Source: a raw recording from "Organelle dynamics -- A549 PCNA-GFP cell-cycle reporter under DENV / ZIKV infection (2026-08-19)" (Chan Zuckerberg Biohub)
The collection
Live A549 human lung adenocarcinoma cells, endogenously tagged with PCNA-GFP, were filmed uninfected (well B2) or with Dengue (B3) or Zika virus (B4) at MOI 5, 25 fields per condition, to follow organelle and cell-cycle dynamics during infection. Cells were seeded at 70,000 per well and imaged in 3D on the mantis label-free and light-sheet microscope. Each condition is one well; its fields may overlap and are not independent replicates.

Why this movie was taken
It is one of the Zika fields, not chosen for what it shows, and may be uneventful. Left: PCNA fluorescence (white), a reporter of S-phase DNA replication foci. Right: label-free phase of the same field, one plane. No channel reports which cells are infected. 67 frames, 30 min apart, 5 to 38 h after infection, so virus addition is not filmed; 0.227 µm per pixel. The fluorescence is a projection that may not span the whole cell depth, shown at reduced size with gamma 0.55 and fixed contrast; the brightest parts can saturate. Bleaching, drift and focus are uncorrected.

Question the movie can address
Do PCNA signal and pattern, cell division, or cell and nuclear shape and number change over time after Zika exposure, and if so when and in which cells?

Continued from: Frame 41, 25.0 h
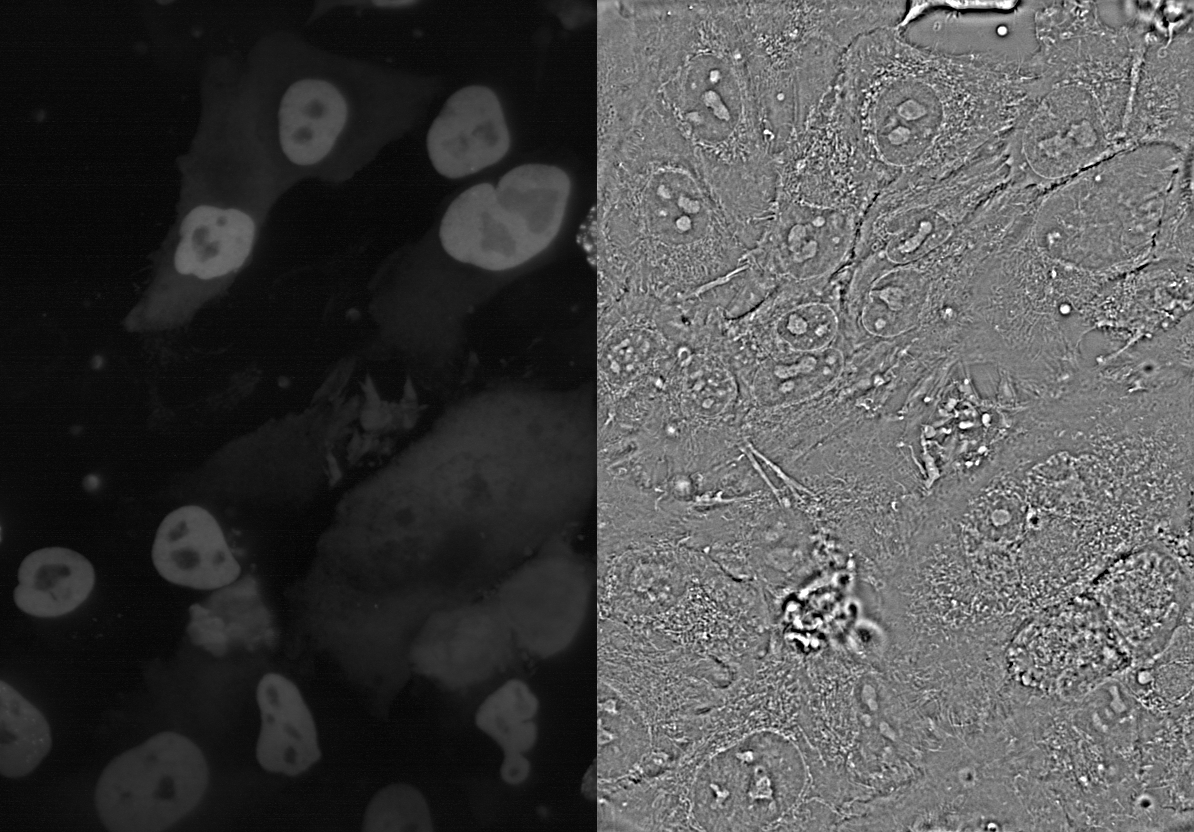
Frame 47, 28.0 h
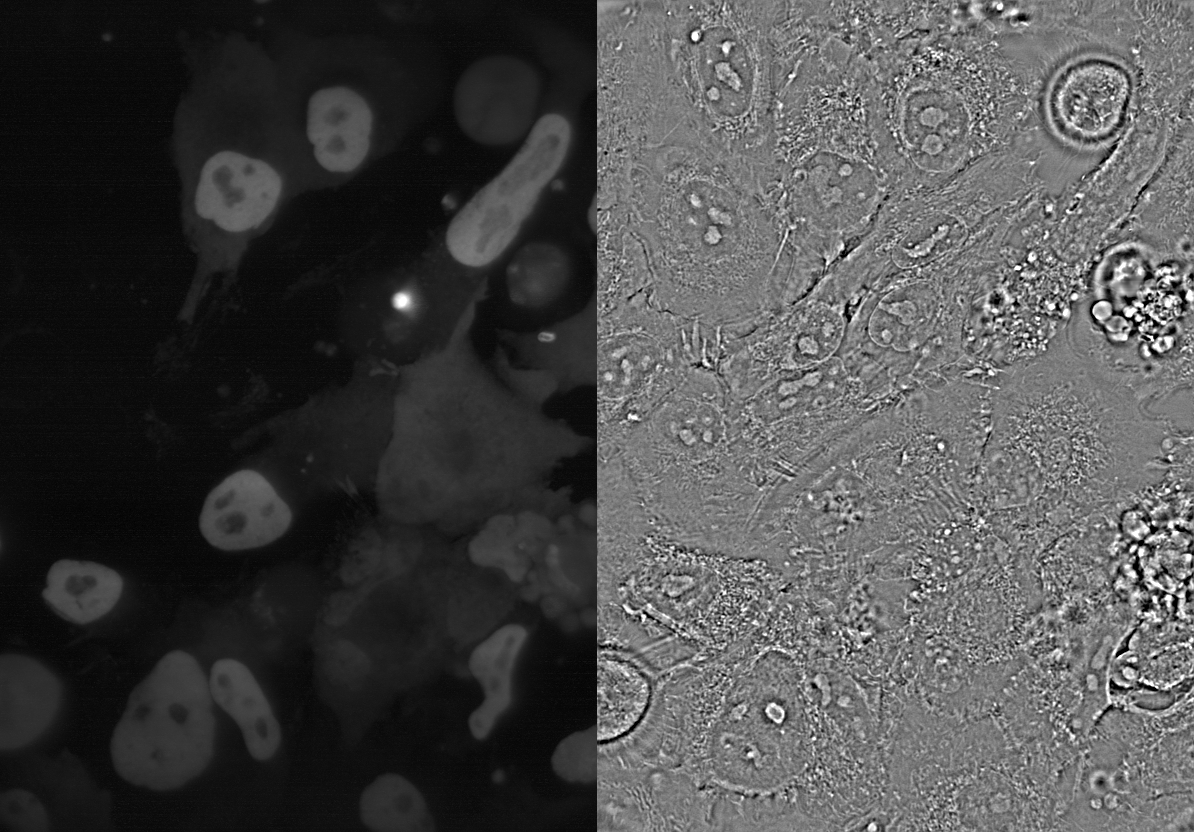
The binucleate cell carries out its joint mitosis, but abnormally. It contracts on retraction fibres by 25.5 h and forms a single sphere at 26.0 h, confirming the shared cytoplasm. Within it the region that excludes PCNA, probably the chromosomes, is branched rather than one straight plate, so the spindle is probably multipolar, as doubled centrosomes could cause. By 26.5 h an upper piece has separated from at least two blebbing pieces below. The upper daughter spreads by 28.0 h with PCNA diffuse. The lower material flattens into what looks like one broad cell, where at least two faint nuclei begin to gather PCNA by 28.0 h, so cleavage was probably incomplete.

Two more cells enter mitosis. An upper-right cell releases PCNA by 27.0 h while still angular and is round by 27.5 h. The left-edge cell does so at 27.5 h and is round at 28.0 h. It lost its dense foci about 5 hours before, but a few faint spots persisted to 27.0 h, perhaps residual replication or repair.

Two blebbing masses appear at the right edge by 28.0 h; the lower involves a daughter of the fifth mitosis, which had spread for about 4 hours and is probably dying. The large lobed nucleus nearer the top narrows into a rod with PCNA retained, probably squeezed. Infection status remains unknown.

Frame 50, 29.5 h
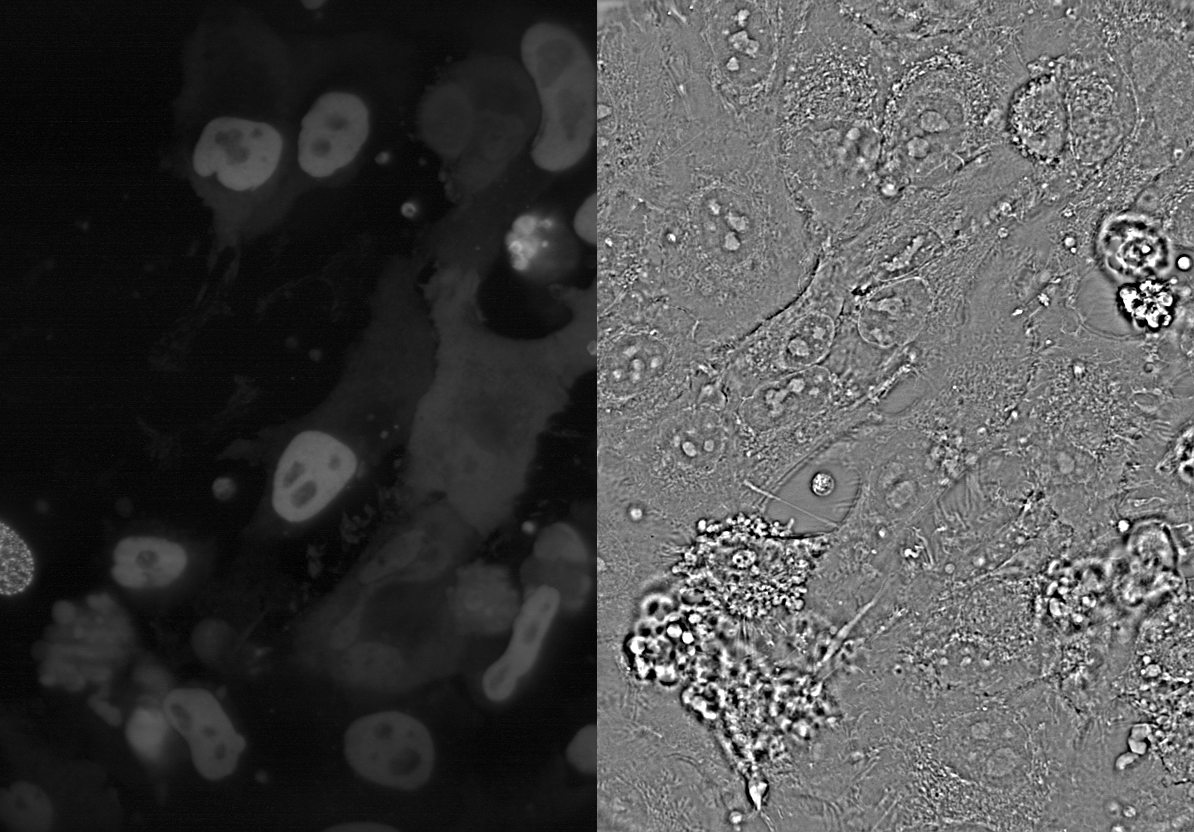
Death and division now run side by side. At lower left, a flat cell with a large, smooth PCNA nucleus collapses within 30 minutes. By 28.5 h it is a granular, contracted mass with a trailing retraction tail, and its PCNA shrinks to a small irregular patch by 29.5 h. It never rounds or cleaves, so apoptosis is more likely than mitosis; it had lost most S-phase foci near 20 h, so it probably died in a long G2. Its upper neighbour contracts and becomes granular by 29.5 h with PCNA still nuclear, perhaps following it.

The upper-right mitotic cell blebs at 28.5 h and forms two spreading daughters by 29.5 h. The left-edge cell blebs from 29.0 h, fitting mitotic exit, though daughters are unclear. At the right edge, the upper mass breaks into PCNA-bright fragments, supporting death. The lower resolves into two bodies, which are the fifth mitosis's two daughters: both bleb by 28.5 h, about 4.5 hours after cleavage, so this is probably death, not a new division.

The binucleate cell's lower daughter shows up to three nuclear profiles holding some PCNA, while the upper one still lacks clear nuclear PCNA 3 hours after cleavage, fitting an abnormal exit. Replication persists in a focus-filled nucleus that comes into view at the left edge from 28.5 h. Infection status remains unknown.

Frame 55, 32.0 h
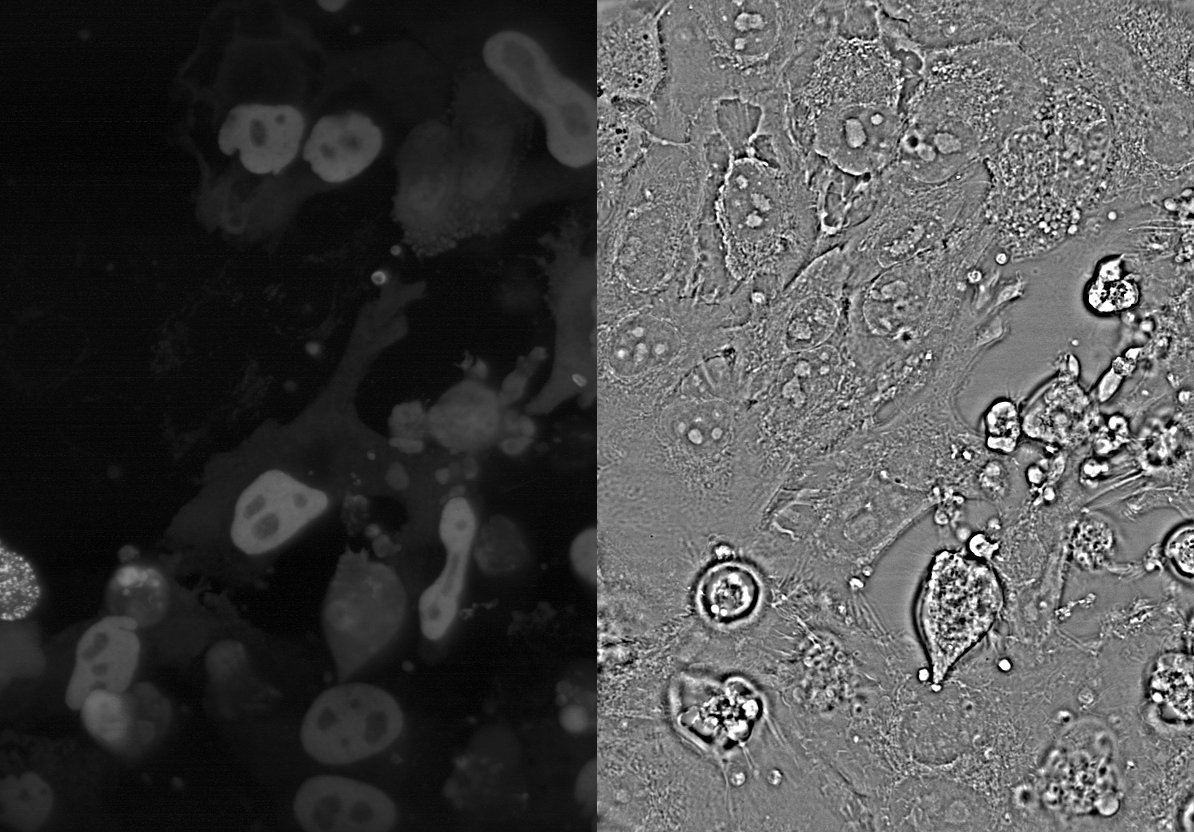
The products of the binucleate cell's mitosis die instead of starting a new cycle. The lower, multinucleate one collapses from flat to a blebbing mass by 30.0 h, then becomes compact and pear-shaped. The upper daughter stays spread through 30.5 h, tears back along beaded retraction strands by 31.0 h and breaks into a rounded body with large blebs by 32.0 h. PCNA never clearly concentrated in the upper daughter's nucleus, while the lower cell had regained some in several nuclei. Multipolar mis-segregation, with failed nuclear rebuilding above, probably led to apoptosis; viral stress could also contribute.

The lower-left neighbour follows as suspected: its PCNA nucleus breaks up by 30.0 h and it ends as a sphere. One of the fifth mitosis's daughters stays a rounded body for two hours without respreading, supporting its death. The left-edge mitotic cell persists as a dim, lobed mass and yields no clear daughters.

The upper-right daughters survive, but 2.5 hours after spreading their nuclei hold PCNA only about 1.4 to 1.8 times as bright as the cytoplasm. The left-edge nucleus keeps its foci. A living central cell extends into the vacated gap. Deaths are now clustering, with no clear new mitosis; infection status remains unknown.

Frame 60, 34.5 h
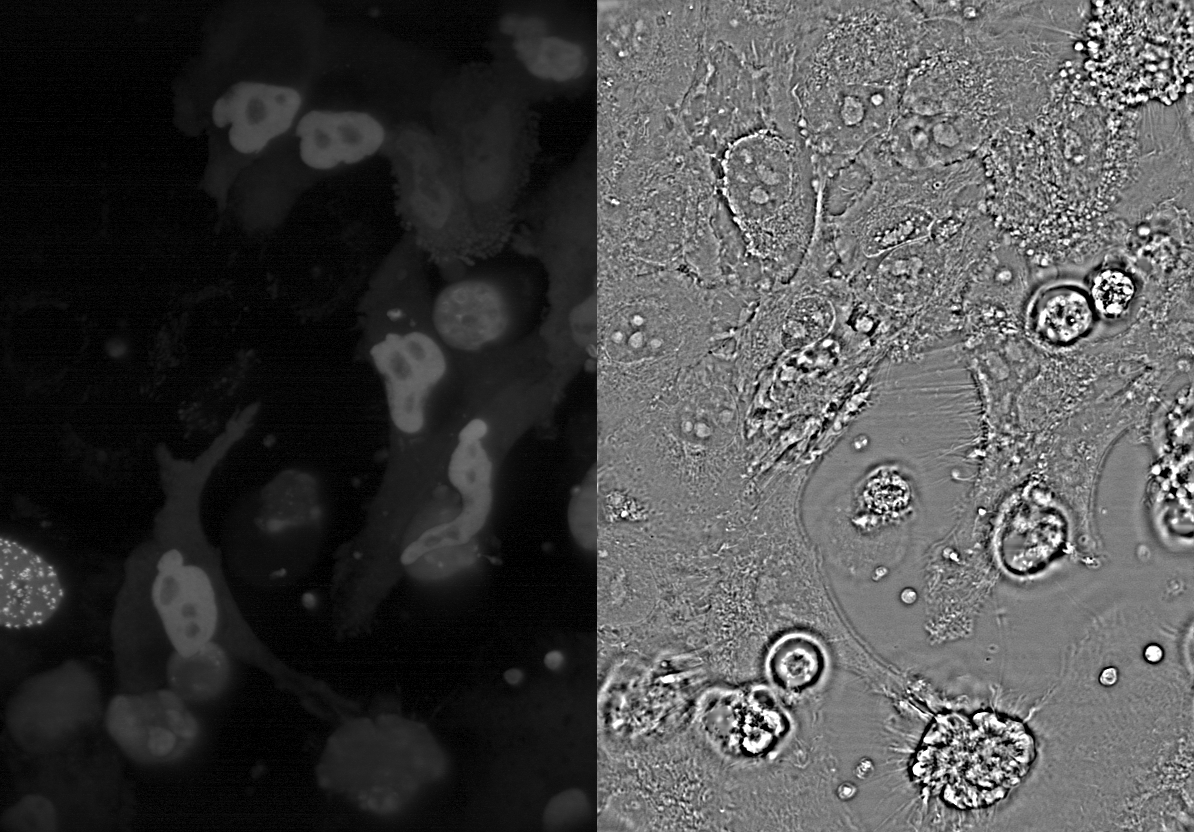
Death now spreads to flat, interphase cells. Two smooth lower nuclei prove to share one cell, which draws in on radial fibres by 33.5 h while PCNA is still nuclear, then blebs all over and becomes a compact mass with diffuse PCNA by 34.5 h. Earlier mitoses released PCNA while the cell was still flat, so this reversed order favours apoptosis. The cell with the dumbbell-shaped nucleus at the upper right looks intact at 34.0 h and has collapsed into a granular mass 30 minutes later, probably the same fate.

The upper corpse from the binucleate division draws in its blebs to a smooth sphere by 33.0 h but never respreads.

Replication still runs: the left-edge nucleus resolves from dense PCNA foci into fewer, separate spots, fitting later S phase. The central cell pulls away, its nucleus becoming lobed, and opens a gap.

The surviving upper-right daughters still show little nuclear PCNA 5 hours after spreading, so slow recovery is not unique to the binucleate division. No new mitosis is clear. Late clustering of deaths fits viral cytopathic effect, but crowding or imaging stress could contribute.

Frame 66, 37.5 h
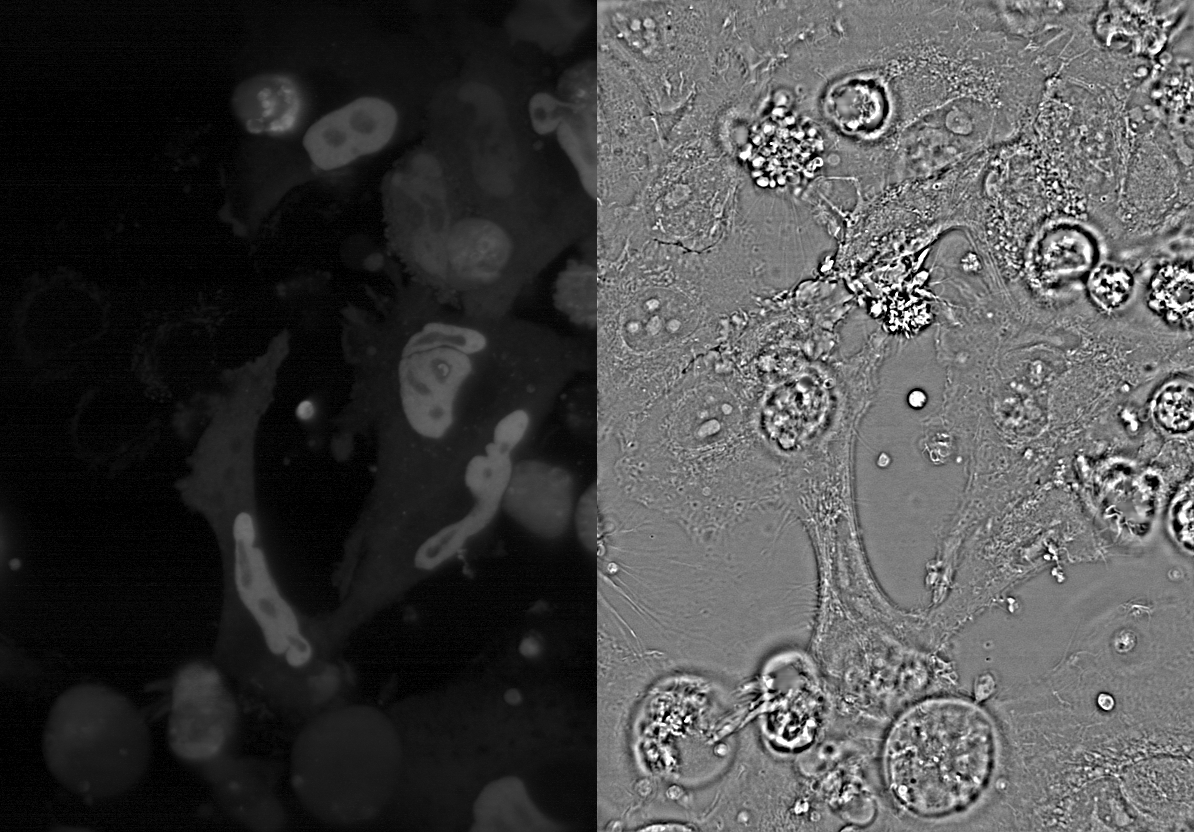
Death now dominates this field, and its later stages become visible. One of the two top nuclei is lobed at 34.5 h, shrinks as its cell blebs at 35.0 h, then breaks into irregular PCNA patches in a rounded corpse by 36.5 h, while its neighbour stays smooth. PCNA-poor cells collapse too, at about 35.0, 36.5 and 37.5 h, so death is not confined to strong reporter expressers. The lower binucleate corpse smooths from a blebbed mass into a large sphere with diffuse PCNA, and one at lower left also balloons. This fits secondary necrosis, when a dead cell loses volume control.

The left-edge nucleus loses its foci by 35.5 h and stays smooth, so S phase can still finish; the cell has left view by 37.0 h, its fate unclear.

The central nucleus extrudes a bud, stretches it into a long process by 36.5 h, then folds back by 37.0 h. PCNA stays nuclear, so cytoskeletal pulling is likelier than rupture. No new mitosis is clear. The lateness and spread of death fit Zika cytopathic effect, but this field cannot prove it.

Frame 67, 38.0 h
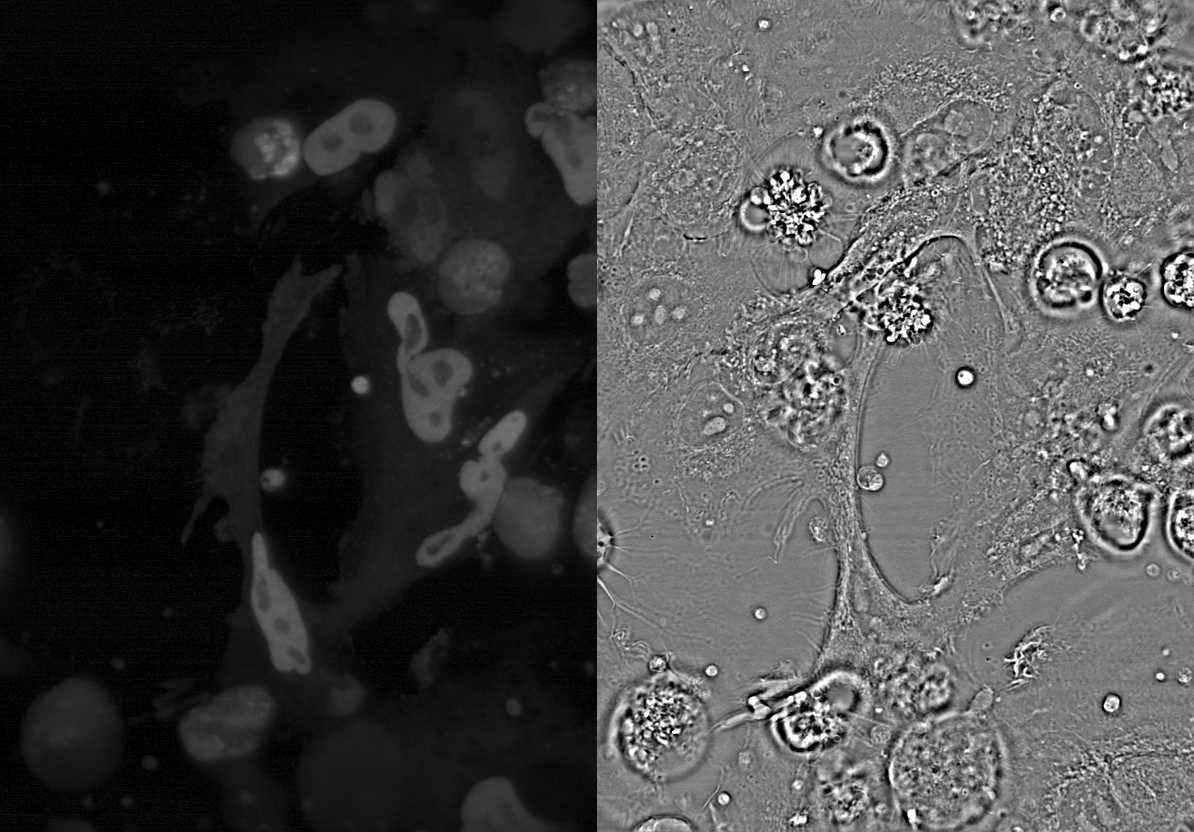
The lower binucleate corpse may be starting to lose plasma-membrane integrity. Since 35.5 h its diffuse PCNA has fallen by roughly a quarter, and by 38.0 h it is dimmer again, with a granular body and softer edge, though still well above background. The ballooned lower-left corpse keeps its signal, so general bleaching is an unlikely cause. Slow leakage of soluble PCNA would extend the suspected secondary necrosis, but focus may contribute, and no sudden rupture is shown. A PCNA-poor corpse left of the gap also appears broader and less compact, perhaps swelling.

Survivors remain mechanically active. The central nucleus unfolds its lobe, joined by a thin neck. The lobe keeps PCNA and what looks like a nucleolus, so it is probably a true nuclear lobe rather than an empty bleb. The cell left of the gap narrows and forks at its upper tip while its nucleus becomes a smoother spindle.

Visible surviving nuclei lack S-phase foci, and no new mitosis is clear. Across this field, cycling dominates until about 28 h, then death. Two uninfected fields filmed over the same hours keep replicating and lose few cells, so the timing fits late Zika cytopathic effect; without an infection marker the cause in any one cell stays open.

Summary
A549 cells cycle through G1, S, G2 and mitosis, and PCNA-GFP reports the steps: foci during replication, a smooth nuclear pool in G1 or G2, and whole-cell signal once the nuclear envelope breaks down. From 5 to about 28 h the cells cycle asynchronously, with divisions from 5.5 h and several S entries up to 18 h. Foci progress from fine and dense to rim-associated, then to a few large clumps; most then vanish within about an hour. S phase takes about 10 to 17 h, but nuclei in uninfected fields can also replicate for 16 h or more, so this is not evidence of viral slowing.

A binucleate cell starts S in both nuclei near 6.5 h. One finishes at about 19.5 h and the other at 21.5 h, then both enter one mitosis at 25 h. Its chromosomes form a branched plate, cleavage is irregular, and the products die at 30 to 32 h.

Isolated probable deaths occur at 18 and 20.5 h. From about 28 h they cluster: cells bleb, contract and fragment, and some corpses later swell, as in secondary necrosis. By 38 h a thinned population survives among open gaps, many with stretched or lobed nuclei.

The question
The movie answers partly. Yes, all these features change. About four in ten segmented nuclei hold PCNA foci before 24.5 h, but about one in ten afterwards; the last clear S-phase nucleus, at the left edge, is seen from 28.5 to 35 h. Mitotic entries continue to 28 h; no clear new one follows. Attached cells fall in number mainly after 28 h, through death of mononucleate, binucleate, recently divided and PCNA-poor cells alike. Both daughters of the 22.5 h mitosis and the left-edge cell that entered mitosis at 27.5 h are among the probable dead. Nuclear distortion appears by 15 h but is most conspicuous at 38 h. Rough, rounded or blebbing cell texture rises from about 3% of the phase image at 27.5 h to 10 to 14% after 30 h. A second Zika field shows a similar rise, whereas two uninfected fields stay below 3% and keep a third or more of their nuclei in S. This favours a Zika effect, and apoptosis of A549 cells by 48 h at high MOI has been reported (cited in PMC7349056). It is not proof: each condition is one well, infected cells are unmarked, and cells enter and leave view.

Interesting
1. No S entry is seen in this field after 18 h, ten hours before deaths cluster. Daughters born at 7.5 h enter S in about 4.5 h, whereas two surviving sisters born near 20.5 h never do in 17 h. This could mean blocked G1 exit through infection, stress or crowding, but another daughter, born at 6 h, also never enters S in 32 h, so some cells pause early. In Zika-infected neural progenitors DNA is largely no longer replicating at 24 h (PMC9093132). The decline is clear, its cause uncertain. Tracking daughters across all B2 and B4 fields, with EdU, p21 and viral-antigen staining, would test it.

2. Daughters recover nuclear PCNA slowly late on. A daughter of the second division reaches about 2.4 to 2.7 times the cytoplasmic level by 1.5 to 2.5 h, and an uninfected pair 2 to 3 times within 1 to 3 h; the upper-right daughters stay near 1.4 to 1.8 from 2.5 to 7.5 h. This could reflect poor envelope rebuilding, weak import or low PCNA. Confidence is moderate, as few pairs were measured. An import reporter and lamin marker, compared with uninfected cells, would separate these.

3. The binucleate cell's nuclei entered S together, finished about 2 h apart, then shared a mitosis that was probably multipolar. Cytoplasm probably sets entry while each nucleus sets its own completion, and the first finisher waits. I am confident of the shared mitosis, less of the waiting. Binucleate cells can divide this way without virus; inducing binucleation in uninfected cells, with chromosome and centrosome markers, would show whether multipolar division alone explains the deaths.

